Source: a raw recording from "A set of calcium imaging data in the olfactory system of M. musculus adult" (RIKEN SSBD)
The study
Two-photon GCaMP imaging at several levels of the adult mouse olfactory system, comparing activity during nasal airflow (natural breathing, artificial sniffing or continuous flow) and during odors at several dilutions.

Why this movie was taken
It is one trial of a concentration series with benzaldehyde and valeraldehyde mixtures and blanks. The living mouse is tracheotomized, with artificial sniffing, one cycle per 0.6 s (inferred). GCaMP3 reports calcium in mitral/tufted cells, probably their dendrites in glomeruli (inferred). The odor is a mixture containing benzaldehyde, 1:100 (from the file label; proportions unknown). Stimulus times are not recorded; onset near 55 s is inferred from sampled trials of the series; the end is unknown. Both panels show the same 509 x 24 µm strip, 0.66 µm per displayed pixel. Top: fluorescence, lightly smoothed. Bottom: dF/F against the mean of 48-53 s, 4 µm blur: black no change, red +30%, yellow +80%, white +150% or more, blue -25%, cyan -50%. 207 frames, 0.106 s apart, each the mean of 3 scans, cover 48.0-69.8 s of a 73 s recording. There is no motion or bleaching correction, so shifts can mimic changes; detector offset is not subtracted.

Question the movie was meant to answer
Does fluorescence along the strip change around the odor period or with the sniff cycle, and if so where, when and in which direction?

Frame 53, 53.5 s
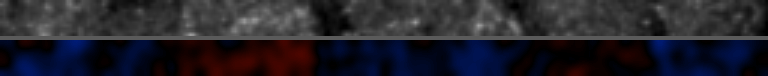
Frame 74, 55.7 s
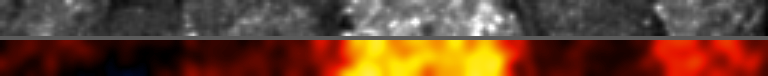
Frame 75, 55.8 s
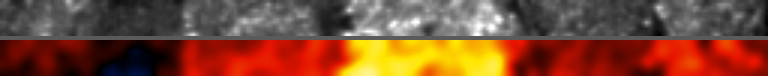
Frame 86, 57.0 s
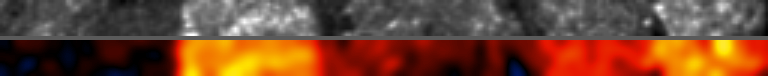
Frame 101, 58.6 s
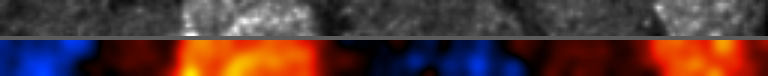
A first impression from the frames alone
Two glomeruli that ripple together before the odor pulse in opposition during and after it. Seen: at 51.7-53.5 s both patches are above baseline together, and the notes record them peaking in the same cycles. Late in the movie the patch beside the far end is high at 69.1 and 69.6 s, when the pre-gap one is low, and the reverse holds at 69.4 s. Their relative timing has therefore changed by a large part of a cycle, and the notes do not discuss this change. From the peak times in the notes, the patch beside the far end roughly keeps its earlier 0.6 s sequence while the pre-gap peaks move later, by perhaps 0.2-0.3 s. Inference: odor or its after-effects delay the pre-gap response within the sniff, possibly through slower input from residual odor, inhibition early in the sniff, or replacement of a mechanical ripple by an odor-driven one. A lasting shift in sniff phase is a different kind of after-effect from a change in amplitude.

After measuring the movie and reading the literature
Two glomeruli go from synchrony to opposition
In one trial in one mouse, two neighbouring spots of the smell centre pulsed together with each artificial sniff before an odor and in opposition after it, because one spot's pulse slid nearly half a sniff later; in four other trials that spot already had the later timing before any odor, or nearly so, and why is untested.

What cannot be tested comes first. There is one trial at this dose in one mouse, no sniff command, no trial order, no calcium-independent channel and no readable source paper. The C slide is seen in 1 of 1 trial at 1:100 and in 0 of 3 other movies where it could be measured.

Artificial sniffing makes most glomerular patches pulse at 1.67 Hz, each with its own timing. The reader said that two of them pulse together before the odor and in opposition later. This is confirmed. The difference E-C is within about 33 ms in 9 of 9 windows before the odor, about 200 ms in 4 of 4 during it, and 285-298 ms of a 599 ms cycle in 8 of 8 late windows. Against patch B, C moves about 255 ms later and E about 36 ms earlier; plausible clock frequencies give 203-291 ms for C. All quadrants of each patch agree, phases jump at patch borders, and sniff-locked image shift is at most 0.033 um.

Could processing produce it? Three-scan averaging leaves 5.7 samples per cycle and acts on all patches equally. The gray panel is not divided by the 48-53 s baseline. The strip is one plane (inferred), and both patches share the frames. The excerpt ends at 69.8 s, so persistence beyond it is unknown.

The interpretation is only partly supported. In the blank E-C is constant. Two valeraldehyde-mixture trials also end near antiphase, but there E moves 138-161 ms and C 4-17 ms. Before odor, C in the 1:100 trial is 260 ms off the other four movies while four anchor patches agree within 30 ms; after odor it is close to its usual phase. So the odd state is the one before the odor. I had favoured a small inverted rhythm being overtaken by a large ordinary one, but the test went against that: the inverted component would have to grow 6-7-fold during the odor. What is seen is an early, strong pulse sliding later through the odor, with a last step near 61.2 s. Declining drive, adaptation or altered inhibition would fit (inference). Carry-over may explain the baseline; it is untested.

Large shifts are not unique to C: late shifts of at least 200 ms occur in 2 of 21 odor patch-trials and 0 of 6 blank ones. The nearest paper opened, PMC7378796, describes odor-evoked phase advance in putative mitral cells. Left as possibly new is the nearly half-cycle slide to a later phase that outlasts the pulse, from an unusual baseline. Repeats in known order with the sniff command would decide.

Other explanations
1. Lasting odor-imposed delay of C (reader). For: real slide later by 255 ms, held to the end of the excerpt. Against: the final phase (-34 ms) is near C's pre-odor phase elsewhere (-11 to +26 ms), so it looks like reaching the usual state. About 0.2.
2. Fixed pre-odor rhythm plus or replaced by a new one at the late phase. Against: needs a 6-7-fold rise of the pre-odor-phase part. In E the same mixture leaves residuals of 0.3-0.6 in the odor. Two populations with their own changing gains are mathematically possible. About 0.15.
3. Mechanical ripple or shared depth motion. Against: patch-wise phases, sharp borders, opposite phases in the same frame, tiny lateral shift. For/untested: no calcium-independent channel, no depth measure. About 0.05.
4. Carry-over from an earlier odor trial explains the inverted baseline. For: E's pre-odor phase (+298) resembles its post-odor phase elsewhere; in Bz2700 the weak C ripple (3%) drifts to about -180 ms relative to B at 67.4 s, partway to the inverted state. Against: noisy (SD 116 ms), trial order unknown. About 0.35 for the baseline.
5. Different field/focus between trials: correlations 0.85-0.96, offset <1 px except blank 2.8 px. May add to cross-trial differences, cannot produce the within-trial slide. About 0.1.
6. Clock, projection or averaging artefact: all patches share frames; clock choice changes the split, not E-C. <0.03.

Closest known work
PMC7378796 (opened in passages) is the nearest paper opened: sniff-locked OSN and M/T activity, with a section on odor-evoked phase shift in putative mitral cells, described as phase advance. Same: odor changes sniff phase of bulb output. Different/left as new: a glomerulus sliding about 255 ms later through and after the odor, ending opposite its neighbour; no post-odor phase was found in the passages read.
Iwata et al. 2017: probable source, not available, not opened.
PMC4672005 (opened in passages): M/T latency compared across concentration and adaptation; responses delayed at lower concentration, consistent with a phase getting later as drive falls; not post-odor glomerular phase.
PMC5719977 (opened in passages): history-dependent mitral responses, slow amplitude; no sniff phase found.
PMC8059884 (opened in passages): diverse glutamate dynamics, some outlasting odor.
PMC3761593 (odor afterimage, Patterson 2013): not available; lead only.

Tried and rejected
Simple two-rhythm overtaking/addition: rejected as first stated. Lateral motion, duplicate frames, saturation: not the cause. Clock choice: changes C's shift 203-291 ms, not the E-C result. Subregion effect: four quadrants agree. Uniqueness of big shifts: rejected; late shifts >=200 ms occur in 2 of 21 qualifying odor patch-trials (C here; left patch A in Val300, -216 ms) and 0 of 6 blank patch-trials; during odor in 3 of 19, all patch A. Measurements against: blank C and E themselves drift about -50 ms; F shifts -49 ms here; A and D ripples nearly vanish late, so they cannot serve as late clocks. Mouse2_14 not available.

